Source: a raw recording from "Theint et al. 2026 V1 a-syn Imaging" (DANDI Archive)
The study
Lewy body dementias involve alpha-synuclein aggregates in cortical neurons and impaired visual perception. Thy1-jRGECO1a mice were injected in primary visual cortex (V1) with alpha-synuclein pre-formed fibrils, which seed aggregates, or a control solution, then imaged awake through a cranial window over the following months, with and without visual stimulation.

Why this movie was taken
It is one of many such recordings. Mouse 595, awake and head-fixed, 2 months after injection; fibrils or control is not stated. Two-photon imaging of upper-layer V1. Left: jRGECO1a fluorescence, a red calcium indicator that brightens when neurons and their processes fire; it does not report aggregates. Right: same field, dF/F above each pixel's 30th percentile, black 0% to white +115%; faint flickering grain is photon noise. Gratings in one of 8 directions were shown to the opposite eye for 1 s, with 3 s gray between; onsets and directions are not in the file. 150 frames, 0-59.6 s, each averaging 4 raw frames (10 Hz), an excerpt of 1500; 1.1 µm pixels. Frames were rigidly aligned (shifts up to 16 raw px); motion in depth and bleaching are uncorrected.

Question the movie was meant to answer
What activity occurs in V1 neurons and their processes while the mouse views gratings, where and when?

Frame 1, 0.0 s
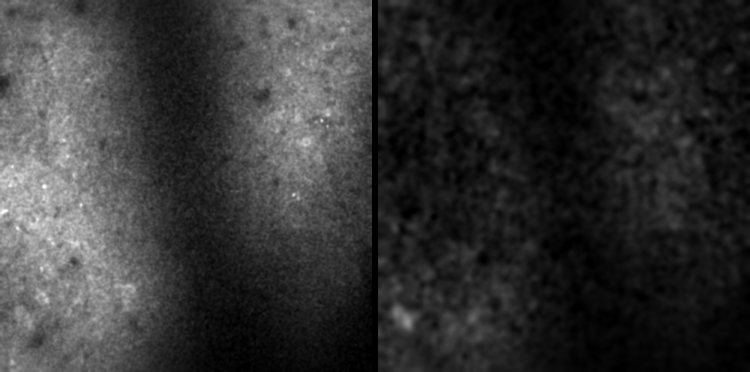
In upper-layer V1, excitatory neurons receive visual drive from the thalamus and layer 4, along with local recurrent, feedback and behavioural-state input. Spikes open voltage-gated calcium channels, and calcium binding brightens jRGECO1a within tens of milliseconds, with decay over several hundred, so each transient outlasts the spikes behind it. In healthy mouse V1, neurons preferring different orientations are intermingled, so a grating usually recruits a scattered subset of cells, while the dense mesh of dendrites and axons (neuropil) sums many inputs. The recording asks which elements fire, and whether they fire together; it cannot show aggregates or, alone, reveal an effect of fibrils.

At this moment the network is mostly quiet. One compact, roughly soma-sized patch, on the more brightly labelled side of the field, stands clearly above baseline, probably one active cell body or two neighbours. Neuropil across the dark band is only faintly and diffusely raised, perhaps weak shared input or slight focus drift. The band itself is probably the shadow of a surface vessel, so its silence is uninformative. Faint rings suggest somata with indicator excluded from nuclei; small dark holes are probably unlabelled cells or capillaries. Fixed bright specks may be indicator accumulated in lysosomes, known for jRGECO1a, rather than firing. Whether a grating is on is unknown.

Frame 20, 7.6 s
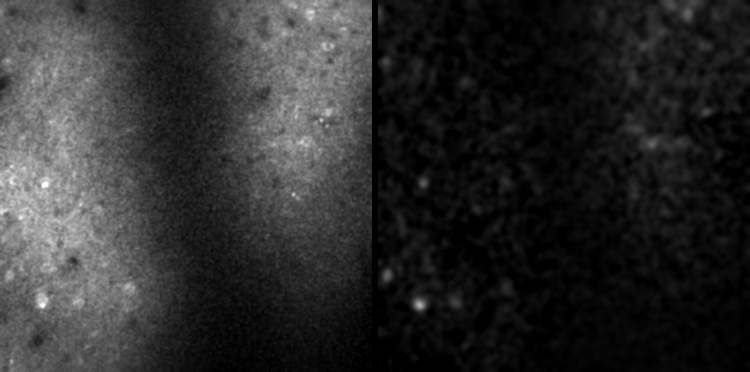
Upper-layer V1 alternates between a shared pulse and sparse firing. At 0.4 s neuropil rises by roughly 15% on both sides of the dark band for well under a second, as one common input to many fine processes would produce. A weaker rise on both sides follows at 4.0-4.4 s, one grating cycle later, when the first note's patch returns and one neuron across the band flares. Two pulses cannot establish visual locking, and arousal could also be shared input.

Between them the network fires as a changing set of cells: a few soma-sized neurons at a time rise above baseline on both sides. Some recur, such as one bright at 1.2 and again at 5.2 s. Others near the upper edge follow at 6.0-6.4 s, one as a bright ring, which supports cytoplasmic calcium around a dim nucleus.

Now neuropil is low, while one neuron active from about 6 s remains bright, probably from sustained or repeated spiking. The unlabelled holes have not moved, so sideways motion does not explain this turnover. Several compact specks keep their brightness through these changes, as non-responsive lysosomal indicator would (PMC4846379).

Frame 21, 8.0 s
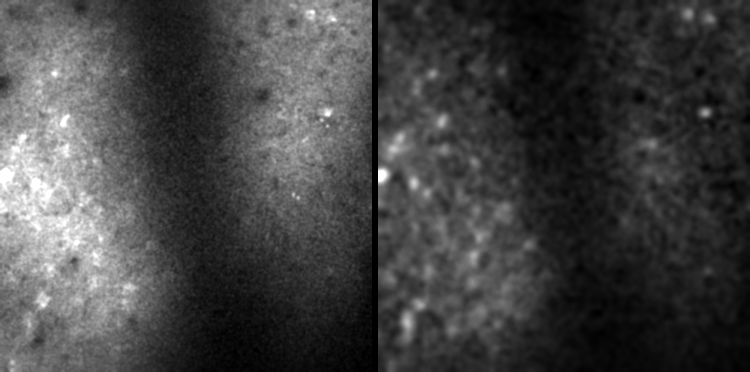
Many elements of the network on the more brightly labelled side become active together within 0.4 s, a sharp change from the sparse firing before. Neuropil there brightens by about 30%, and a scatter of small spots, probably somata and cut-through dendrites, stands above it. One cell at the edge of the field reaches the top of the dF/F scale, which suggests a burst of spikes. The first note's patch joins again. Across the dark band only a few cells and a much smaller neuropil rise appear, so recruitment is uneven.

This follows the broad rises at 0.4 and 4.0 s by whole grating cycles, which strengthens the case for visual drive through shared thalamic and recurrent input, though arousal or movement could also contribute. Dark holes and bright specks hold their positions, so sideways motion did not cause the surge. One ring-shaped soma across the band is lost and the neuron active at 7.6 s dims within the same 0.4 s; calcium clearance or a small change in depth could explain either.

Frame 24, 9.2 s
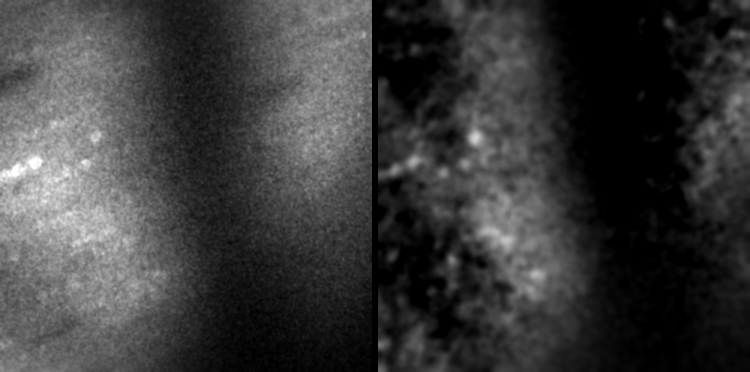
Between 8.0 and 8.8 s, the broad network response winds down. Neuropil calcium falls over under a second, as expected when shared drive ends and jRGECO1a's calcium clears. The active cells do not all fade together: the edge neuron dims gradually, another peaks at 8.4 s, and new soma-sized spots stand out among those fading. Some of this turnover is probably a change of focal plane, since ring-shaped somata come into view on both sides by 8.8 s.

By 9.2 s the mouse has probably moved, shifting its brain under the window. The vessel shadow and dark holes are displaced the same way, and the holes are drawn into streaks. Apparent activation along the shadow's border, and silence beside it, therefore mostly reflect tissue displacement. The beaded line is probably the edge neuron smeared, not a firing dendrite. Real firing cannot be separated from movement here. The 8.0 s rise preceded this, so arousal or the start of movement becomes a stronger alternative to grating drive.

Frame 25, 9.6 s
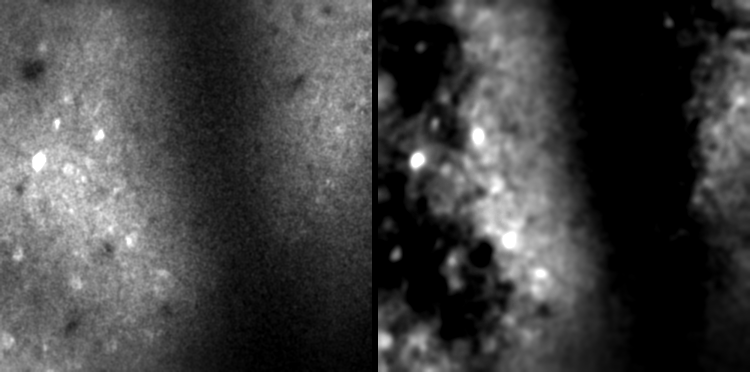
The brain has probably come nearly to rest in its displaced position, so most of the apparent surge in firing is tissue that has come back into sharp view. Holes that were streaks at 9.2 s are compact again, and the beaded line has collapsed into one bright, soma-sized spot, supporting my reading of it as the edge neuron smeared by movement. Several other spots sharpen at nearly the same places, as expected when their light is no longer spread along a path.

These neurons or specks now lie over pixels whose baseline came from dimmer neuropil, so they can look strongly active without new spikes. The same offset explains the raised strip along the vessel shadow and the black disc where an unlabelled hole now sits. The edge neuron may still hold calcium from its 8.0 s response, and movement-linked arousal could be driving real firing, but neither can be separated here. Nor can any grating response be judged until the tissue returns.

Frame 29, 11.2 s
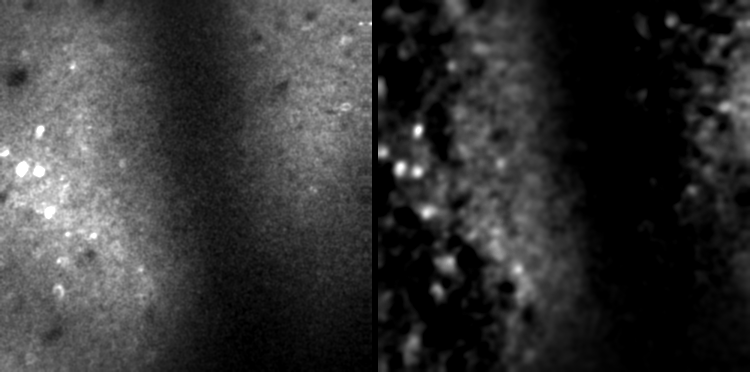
A small cluster of neurons beside the edge neuron probably begins firing at 10.8 s, on top of the movement effects. One immediate neighbour, dark at 10.4 s, lights up and nearby spots brighten while the unlabelled holes keep their positions, so sideways displacement cannot explain it. A depth change could contribute, because another spot nearer the vessel shadow fades as they appear.

By 11.2 s the brain has slid partway back: holes, shadow and edge neuron shift together, and the raised strip weakens, supporting my view that it was mostly offset. The neighbour rides along and stays bright, and another soma-sized spot joins. Ring-shaped cells sharpen on both sides, so focus has probably changed too.

The edge neuron stays bright more than 3 s after 8.0 s, too long for calcium left from one burst; renewed spiking or steadily high indicator fluorescence is likelier. This clustered activity falls off the 4-s rhythm, so arousal or spontaneous firing is as plausible as grating drive.

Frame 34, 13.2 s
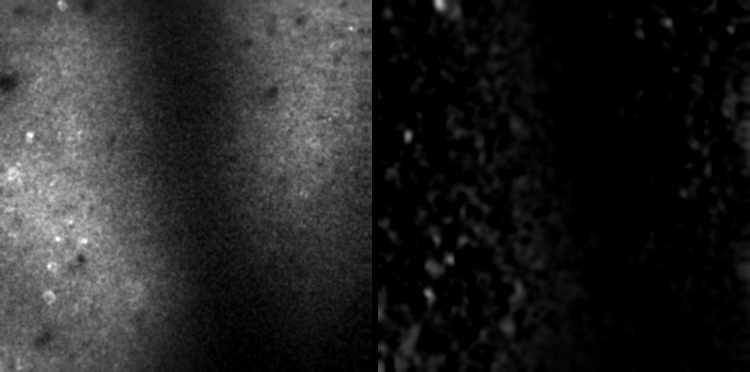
The network responds again at 12.0-12.4 s, then returns nearly to rest by 13.2 s. Neuropil dips at 11.6 s, then brightens by about 10-20% on both sides, while the edge neuron re-brightens and a changing set of other somata joins, including one near the lower edge. The unlabelled holes barely move during this rise, so sideways displacement cannot explain it.

Broad rises near 0, 4, 8 and 12 s now make grating-locked drive more likely, probably relayed through thalamic and recurrent input. Arousal and focus changes remain possible. The different cells recruited could reflect different grating directions.

The edge neuron dims to a ring at 11.6 s and again at 13.2 s, which favours repeated spiking over the steadily high fluorescence I had considered. Its neighbour also falls to a faint ring by 11.6 s, losing at least half its brightness in 0.4 s; jRGECO1a clearing after a burst could do that, although the two dimming together leaves a small depth change possible.

By 13.2 s the tissue has slid further back and the raised strip is nearly gone, so later activity should be easier to interpret.

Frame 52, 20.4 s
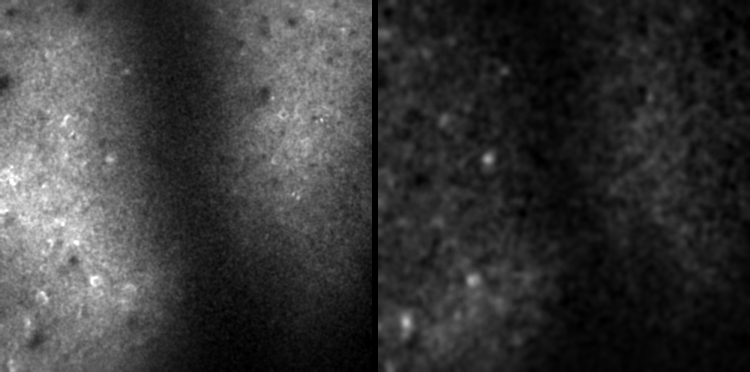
The network gives its widest cell-body response so far at 18.0 s, then falls quiet within a second. Before that firing builds sparsely: neuropil barely rises near the expected 16-s beat, one neuron across the vessel shadow brightens from 14.4 to 15.6 s, and the edge neuron is bright at 16.8 and 17.6 s, suggesting repeated spiking. Neuropil leads the main event, rising about 10-15% on both sides at 17.6 s. Many somata join at 18.0 s, about twelve standing clearly above their surroundings, and almost none is left by 18.8 s.

The event falls about midway between expected 4-s peaks, so it weakens my suggestion that broad rises are simply grating-locked; recurrent spontaneous firing or arousal could drive it. The rapid loss suits ended spiking and calcium clearance. Holes stay put and one ring-shaped soma remains sharp, arguing against sideways movement or a large focus change.

At 20.0-20.4 s neuropil rises as strongly on both sides but with only a few bright somata, back on the 4-s rhythm. Widespread input, perhaps visual, may be recruiting few cells here. Among them is the first note's patch, also active near 4 and 8 s, which fits a cell answering repeated stimuli.

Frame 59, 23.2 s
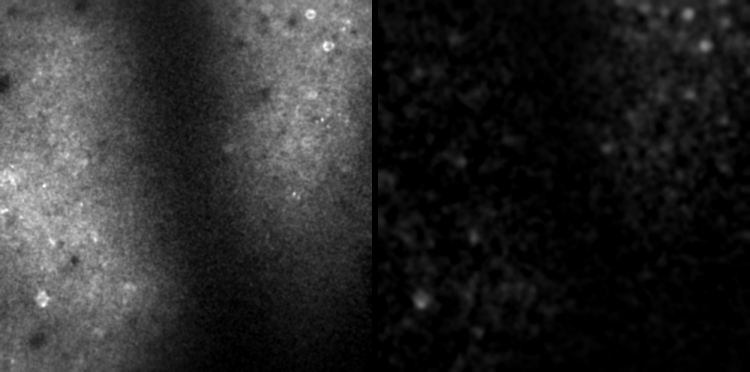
Upper-layer V1 drops from broad, weak recruitment back to sparse firing. Neuropil calcium falls by 21.2 s, consistent with shared drive ending, which a brief grating response would do. Two somata then stand out near the top of the scale: one beside an unlabelled hole dims over the next second, while the other almost vanishes by 21.6 s and returns in the same place by 22.4 s. That return favours separate spike bursts. The edge neuron flares too, from 22.0 to 22.4 s, and has dimmed by 22.8 s.

Holes and steady bright specks keep their places and the fine texture of the tissue changes little, so this turnover is probably mostly firing. The ring-shaped soma beside the hole across the shadow, faintly raised at 20.8 s, fades by 21.2 s as the neuropil does.

One neuron near the lower margin stays raised from 21.2 to 23.2 s, suggesting sustained spiking. By 23.2 s activity favours the far side of the shadow, where one ring-shaped soma near the upper edge has been raised on and off since 22.0 s and a second brightens. This could be local recurrent firing, falling before the next expected 4-s peak.

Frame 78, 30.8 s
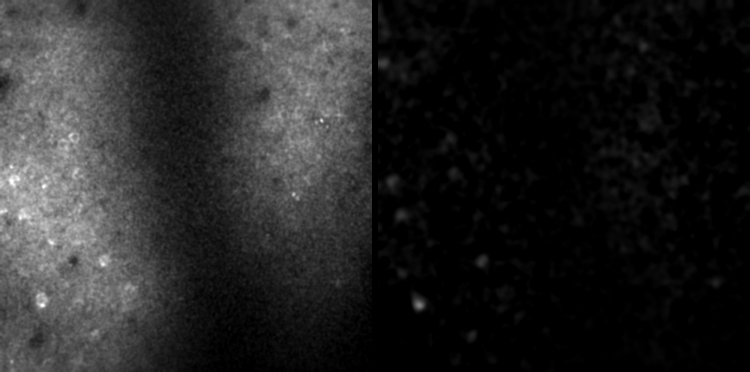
Upper-layer V1 gives two more broad responses, at 24.0-24.8 and 28.4 s, with sparse or little firing between them. Neuropil on the brighter side rises both times, joined at 24.8 s by a clear rise across the vessel shadow, and is nearly silent at 26.0, 27.2 and 29.6 s, so these look like brief pulses of shared input. They fall 4 and 8 s after the 20.4 s rise, restoring support for grating drive that the off-beat 18.0 s event had weakened.

The clearest evidence is in single cells. One neuron beside a hole across the shadow, which also flared at 4.0 s, is bright in both responses but not at 25.6 or 27.2 s, although it brightens more weakly off the beat at 30.0 s. The first note's patch near the lower margin is strong at 24.0-24.8 s, as it was near 4, 8 and 20 s, and weak at 28 s. Such repeats on the beat suggest visual drive, but directions are unknown, so tuning cannot be judged.

A separate group of somata at 25.6 s suggests spontaneous or late firing. By 30.8 s neuropil is low and a few somata remain raised, including the lower-margin neuron active at 23.2 s. Holes hold their positions throughout.

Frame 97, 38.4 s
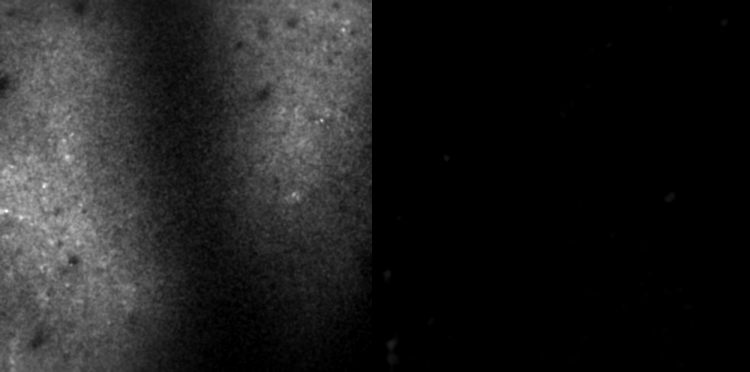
Upper-layer V1 gives two more brief, broad responses, at 32.0 and 36.0 s, then falls nearly silent. Neuropil rises on the brighter side each time, with a smaller rise across the vessel shadow, and has dropped by 33.2 and 37.2 s. Continuing the roughly 4-s series strengthens the case for grating-locked shared input, though arousal is not excluded.

The strongest recruits differ. The edge neuron and several cells near the lower margin lead at 32.0 s; at 36.0 s the bright cell beside the hole across the shadow dominates, as it did near 24.4 and 28.4 s. It is only weakly raised at 32.0 s, which could reflect direction preference, trial variability or depth. The first note's patch joins both responses, more strongly at 36 s.

Two somata raised at 30.8 s, the lower-margin neuron and one beside the hole on the brighter side, brighten together again over 34.0-34.4 s with little neuropil signal. Holes and bright specks are equally sharp before and after, so co-firing is likelier than a returning focal plane. By 38.4 s the rings have faded into the neuropil while holes and specks remain sharp, so the quiet is probably mostly low activity, though a very small depth change cannot be excluded.

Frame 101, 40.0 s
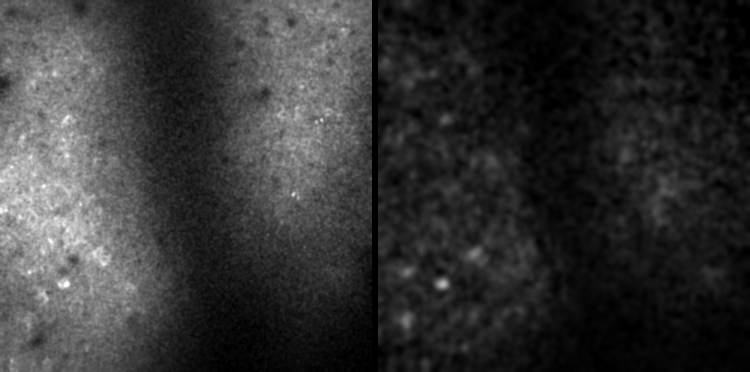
Upper-layer V1 leaves its quiet state in two steps: a few cells fire first, then much of the network rises at 40.0 s. A ring-shaped neuron beside an unlabelled hole on the brighter side lights up at 39.2 s and strengthens at 39.6 s, when a second soma near the upper edge flares briefly. Neuropil across the vessel shadow also begins to rise by 39.6 s, then neuropil rises more strongly and on both sides at 40.0 s. By then the first neuron has dimmed, and a different one below the hole is the brightest.

The broad rise comes 4 s after the 36.0 s response, adding another beat in favour of grating-locked shared input. The early firing could be spontaneous or the front edge of that drive; a handover from one cell to another within a second shows that the early cells need not be the ones the broad input excites most.

The hole and the bright specks stay put and stay sharp from the quiet into the surge, so neither sideways movement nor a large focus change explains it. Arousal could still add to the drive.

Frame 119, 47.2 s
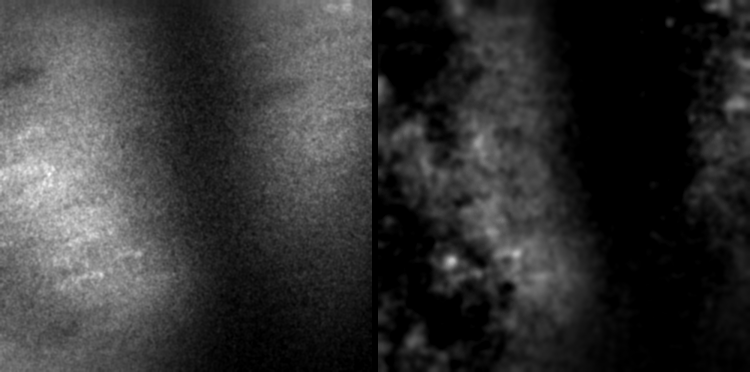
Upper-layer V1 cycles through broad and sparse firing once more before the mouse probably moves and disrupts the readout. At 40.4 s the cell beside the hole across the shadow and the first note's patch are both strong, and neuropil then falls by 41.2 s as two touching somata beside the other hole flare together. One of the two, probably the cell that led at 39.2 s, is bright again at 42.4-42.8 s, dark at 43.6 s and visible again from 44.0 to 46.4 s, suggesting separate spike bursts. Smaller neuropil rises at 41.6 and 42.8 s fall off the 4-s rhythm, so spontaneous or state-driven input also recruits the network.

The next broad rise begins at 44.0 s, on the beat, and lasts until 44.8 s, with the far-side neuron flaring once more. Spots are drawn into streaks from the same moment although the holes keep their positions. Movement therefore starts with this response, and arousal could have added to any grating drive.

By 47.2 s holes and shadow are displaced and smeared, as at 9.2 s. The raised strip beside the shadow is therefore mostly offset. The brightest spot lies where an unlabelled hole was, so its dim baseline probably makes shifted tissue look active. Firing cannot be judged here.

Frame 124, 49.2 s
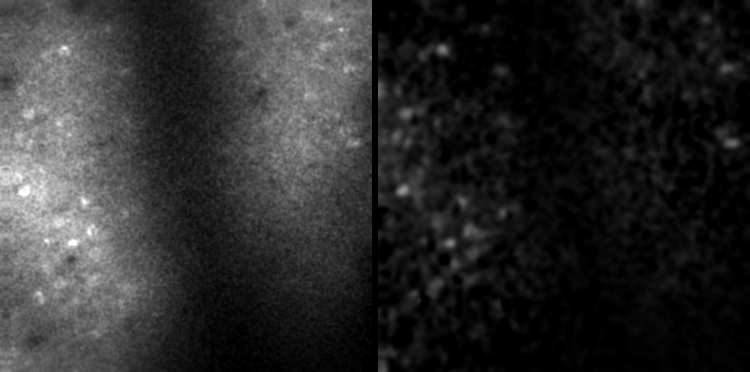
The mouse probably keeps moving for another 1.6 s, so the brain shifts back and forth under the window and hides much of the network's true firing. The holes and vessel shadow stay displaced through 47.6 s, swing mostly back at 48.0 s, shift out again by 48.4-48.8 s and come home in better focus at 49.2 s. The raised strip along the shadow follows those swings, and its loss within 0.4 s is too fast for jRGECO1a decay. The brightest spot keeps its place while tissue slides past, and the unlabelled hole reoccupies it at 49.2 s, confirming a baseline artefact.

At 48.8 s several somata or processes smear into parallel streaks, and the same tissue on the brighter side is roughly 15-20% brighter than at 47.6 s, when it was similarly displaced. Offset cannot explain that, so real neuropil firing near the expected 48-s beat is plausible. The rise is late and weak across the shadow, and blur or a depth change may contribute, so the response is not secure.

By 49.2 s the readout is usable again: neuropil is low, with scattered, modestly raised somata on both sides, so no strong movement-linked activation has outlasted the displacement.

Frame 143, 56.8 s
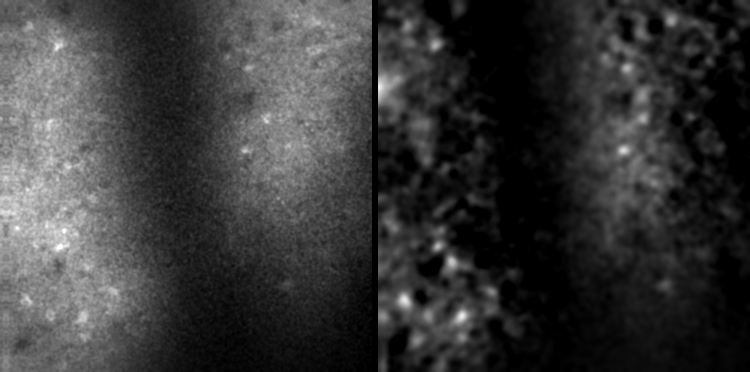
Upper-layer V1 falls nearly silent from 49.6 to 51.6 s, gives one broad response on the 4-s rhythm, and is then obscured by movement. Ring-shaped somata and holes stay sharp during the quiet, so simple defocus is unlikely. One ring-shaped neuron across the vessel shadow flares alone at 50.4 s and is dim again 0.4 s later, an off-beat burst.

At 52.0-52.4 s neuropil climbs on both sides, by about 20-30% from its 50.8 s low, with several somata, and has fallen by 52.8-53.2 s. The rise looks faint only because it starts from a low level. Its timing and breadth match the earlier beats and extend the series.

From 54.0 s the mouse probably moves: cells smear into parallel streaks, and by 55.6 s the holes shift. One neuron near the upper edge, already bright at 53.6 s, flares at 55.6 s in raw fluorescence, so a spike burst is likely. At 56.0 s the far-side neuron that answered several earlier beats is a bright ring in raw fluorescence too.

At 56.8 s the displaced tissue gives a wide surge, a raised strip and black discs that are partly offset. Yet the same tissue brightens by about 20% on both sides from 55.2 to 56.4 s, so a real response near 56 s is likely, whether visual or movement-linked.

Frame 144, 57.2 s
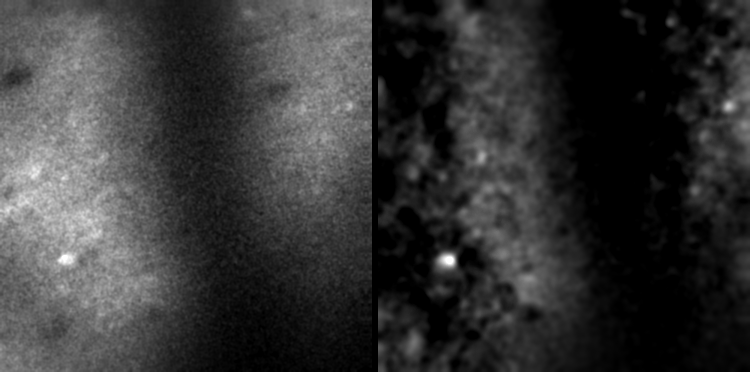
The mouse is probably still moving, and its brain has now swung through its resting position to the opposite side within 0.4 s. The vessel shadow and unlabelled holes travel together, and the raised strip switches from one border of the shadow to the other while the first border goes black. That reversal shows that the strips themselves are offset, and neither is evidence of where the network fired. In the tissue itself neuropil is lower than at 56.4-56.8 s, as if the response near 56 s were waning.

One soma on the brighter side now stands out strongly, next to the same unlabelled hole that the touching pair flared beside near 41 s, but on its opposite flank, so it is another cell. Its raw fluorescence is the brightest in the field and well above what that place showed before the swing, so baseline offset alone cannot explain it. A spike burst is plausible, perhaps with movement-linked arousal. However, fine spots are lost across the shadow and holes are drawn out sideways, so a new focal plane could also have exposed this cell.

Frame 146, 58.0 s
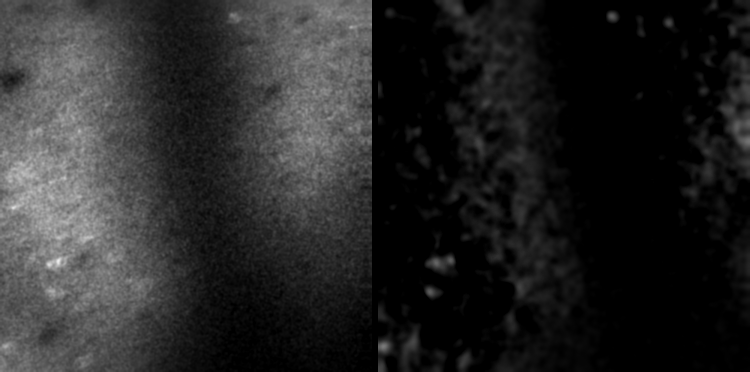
Calcium is probably falling in both the neuropil and the cell that stood out at 57.2 s, although movement still blurs the readout. The soma beside the unlabelled hole fades stepwise over 0.8 s, a pace that suits jRGECO1a clearing after a spike burst. Sideways streaking at 58.0 s also spreads its light, so some of the loss is probably motion. As it dims it resolves into two touching spots, perhaps two neighbouring cells or one soma smeared; they lie across the hole from the pair that flared near 41 s. A smaller neighbour is clearer below at 57.6 s and persists, either newly active or brought into focus as the hole sharpens.

Neuropil in the same tissue falls by about 10% on both sides between 57.2 and 57.6 s, while the displacement barely changes, so this loss is not offset; it suits the end of the response near 56 s, though a depth change could also dim the tissue. The raised strip along the shadow weakens sharply only at 58.0 s, when the holes and shadow have slid about halfway home, so its fading is mostly the offset shrinking. Whether the calcium now clearing came from a grating or from movement-linked arousal remains unresolved.

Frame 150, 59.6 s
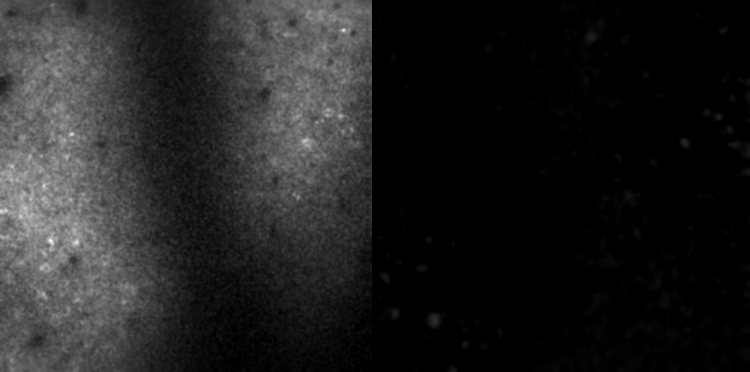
Upper-layer V1 falls quiet as the brain settles, then begins a weak, scattered rise. At 58.4 s the holes slide most of the way home and the raised strip almost vanishes within 0.4 s, as an offset does when the tissue returns. The touching spots beside the hole outlast the strip, then dim to near baseline by 58.8 s, which suits clearance after a burst, though refocusing may help.

At 58.8-59.2 s neither somata nor neuropil rise above baseline, and fluorescence is at its lowest in the recording, despite sharp holes and specks, so blur does not explain the quiet. Several specks stay bright throughout, as steady, probably lysosomal, indicator would; because they do not dim with the neuropil, a loss of laser light is unlikely. Low calcium is the simplest reading, though bleaching of the responsive indicator or depth might deepen it.

At 59.6 s neuropil climbs by several percent on both sides and a few somata brighten faintly while the holes hold still. This could be the front edge of a grating response near 60 s, but the excerpt ends before that can be tested.

